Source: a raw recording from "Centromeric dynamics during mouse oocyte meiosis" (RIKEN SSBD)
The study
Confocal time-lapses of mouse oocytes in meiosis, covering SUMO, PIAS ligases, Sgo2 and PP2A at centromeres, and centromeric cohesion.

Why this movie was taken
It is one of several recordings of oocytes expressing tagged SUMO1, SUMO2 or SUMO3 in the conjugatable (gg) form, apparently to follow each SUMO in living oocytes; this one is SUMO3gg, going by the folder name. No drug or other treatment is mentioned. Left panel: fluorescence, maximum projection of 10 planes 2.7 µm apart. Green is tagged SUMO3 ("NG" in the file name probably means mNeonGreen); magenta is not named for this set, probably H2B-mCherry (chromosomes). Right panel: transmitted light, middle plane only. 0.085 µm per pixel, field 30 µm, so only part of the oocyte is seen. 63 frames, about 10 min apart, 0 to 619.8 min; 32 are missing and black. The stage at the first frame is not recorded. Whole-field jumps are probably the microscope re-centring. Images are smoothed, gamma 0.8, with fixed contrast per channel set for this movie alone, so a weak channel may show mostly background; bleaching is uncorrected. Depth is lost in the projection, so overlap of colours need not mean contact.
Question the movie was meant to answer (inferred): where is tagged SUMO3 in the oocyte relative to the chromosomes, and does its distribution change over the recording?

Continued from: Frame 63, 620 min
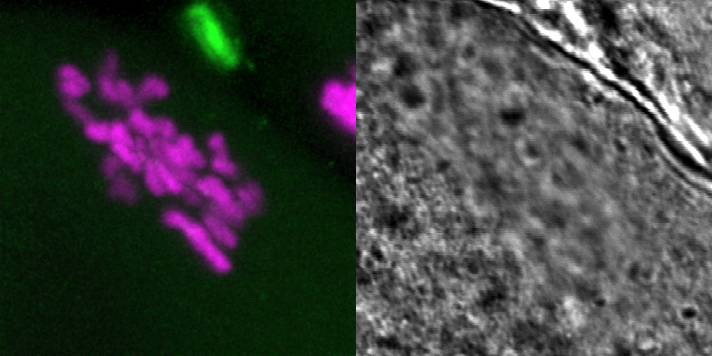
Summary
SUMO is attached to proteins by ligases and removed by SENPs, so its location can change as meiotic structures form and dissolve. At 0 min, the prophase-I oocyte held SUMO3 throughout its nucleus, over much of the chromatin and in two nucleolar-edge bodies. By 10 min, the soluble nuclear pool had dispersed, most likely through envelope breakdown, but a SUMO3 coat stayed on the chromatin. The chromosomes condensed by 30 min, still coated, and spread around an open middle by 60 min, probably on an early spindle, losing most of that coat. Bivalents lay increasingly parallel from 140 to 190 min, before forming a compact belt by 270 min. Stray chromosomes moved in and out through 420 min, as expected while attachments are corrected. The spindle probably tilted near the cortex by 480 min, as SUMO3 foci returned to the bivalents. Homologues probably separated between 500 and 550 min, in missing frames; a second chromatin mass beyond the boundary at 620 min supports this. SUMO3 then covered the retained set, resolved into foci at 590-600 min, and gathered between the two cells, probably at the midbody. By 620 min the foci had faded and the set had spread without forming a metaphase II plate.

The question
The movie answers this largely. SUMO3 is nuclear, overlapping chromatin and in bodies (0 min), then a coat on chromatin (10-30 min) with one focus among the chromosomes (30-60 min). Both fade by 80 min, and chromosomes carry no detectable SUMO3 from about 100 to 420 min. Foci reappear on bivalents from 450 min and are clear at 480-500 min; SUMO3 is diffuse over the retained set at 550-560 min, in about 15 foci at 590-600 min, and almost gone by 620 min. A separate chromatin-free patch (550-560 min) becomes a bar at the oocyte-polar body boundary (620 min). The chromosomal signal is not bleed-through, because equally bright chromosomes lack it in mid-prometaphase. The late foci are probably centromeric or pericentromeric, since many bivalents carry them and at 590 min they favour the side away from the midbody; without a centromere marker this is not proven. A weak pool may persist below detection in between. Free and conjugated SUMO3 cannot be distinguished. Other SUMO3gg oocytes of the set also lose chromosomal SUMO3 early and regain it late.

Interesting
1. SUMO3 leaves the chromosomes in early prometaphase and returns as foci before anaphase I, strongest at 590 min. I am confident of the loss and return, moderately of a centromeric site. Rising cytoplasmic SUMO3 may contribute to the return. Co-image a centromere marker and Sgo2, compare conjugation-deficient SUMO3, and remove PIAS activity in metaphase I to test whether cohesion protection suffers.

2. SUMO3 accumulates at the division boundary after probable anaphase I. I am confident of the accumulation, moderately of the midbody identity. Another oocyte of the set ends with a bright, disc-like SUMO3 body about 7 µm wide beside the polar-body chromatin, which could be such a structure seen face-on or a SUMO-rich body inside the polar body. Antibody staining found SUMO-2/3 only on chromosomes in anaphase I (PMC11496499), so the tag or later timing may matter. Co-image tubulin and a midbody marker, and inhibit SUMOylation after anaphase onset to see whether extrusion fails.

3. The two nuclear SUMO3 bodies vanish by 10 min, and one focus appears by 30 min and is gone by 80 min. It could be a nucleolar remnant or a newly assembled body. The disappearance is clear, the origin uncertain. Image every minute with nucleolar and nuclear-body markers, and test whether SENP inhibition prolongs it.

4. The retained chromosomes spread from about 12 to 22-23 µm, steadily over 30 min (590-620 min), as their SUMO3 foci fade. This could be rapid meiosis II spindle assembly, or partly rotation or loss of the midzone's constraint. The spreading is clear, its cause only a guess. Use three-dimensional tubulin imaging, with microtubule depolymerisation just before spreading.

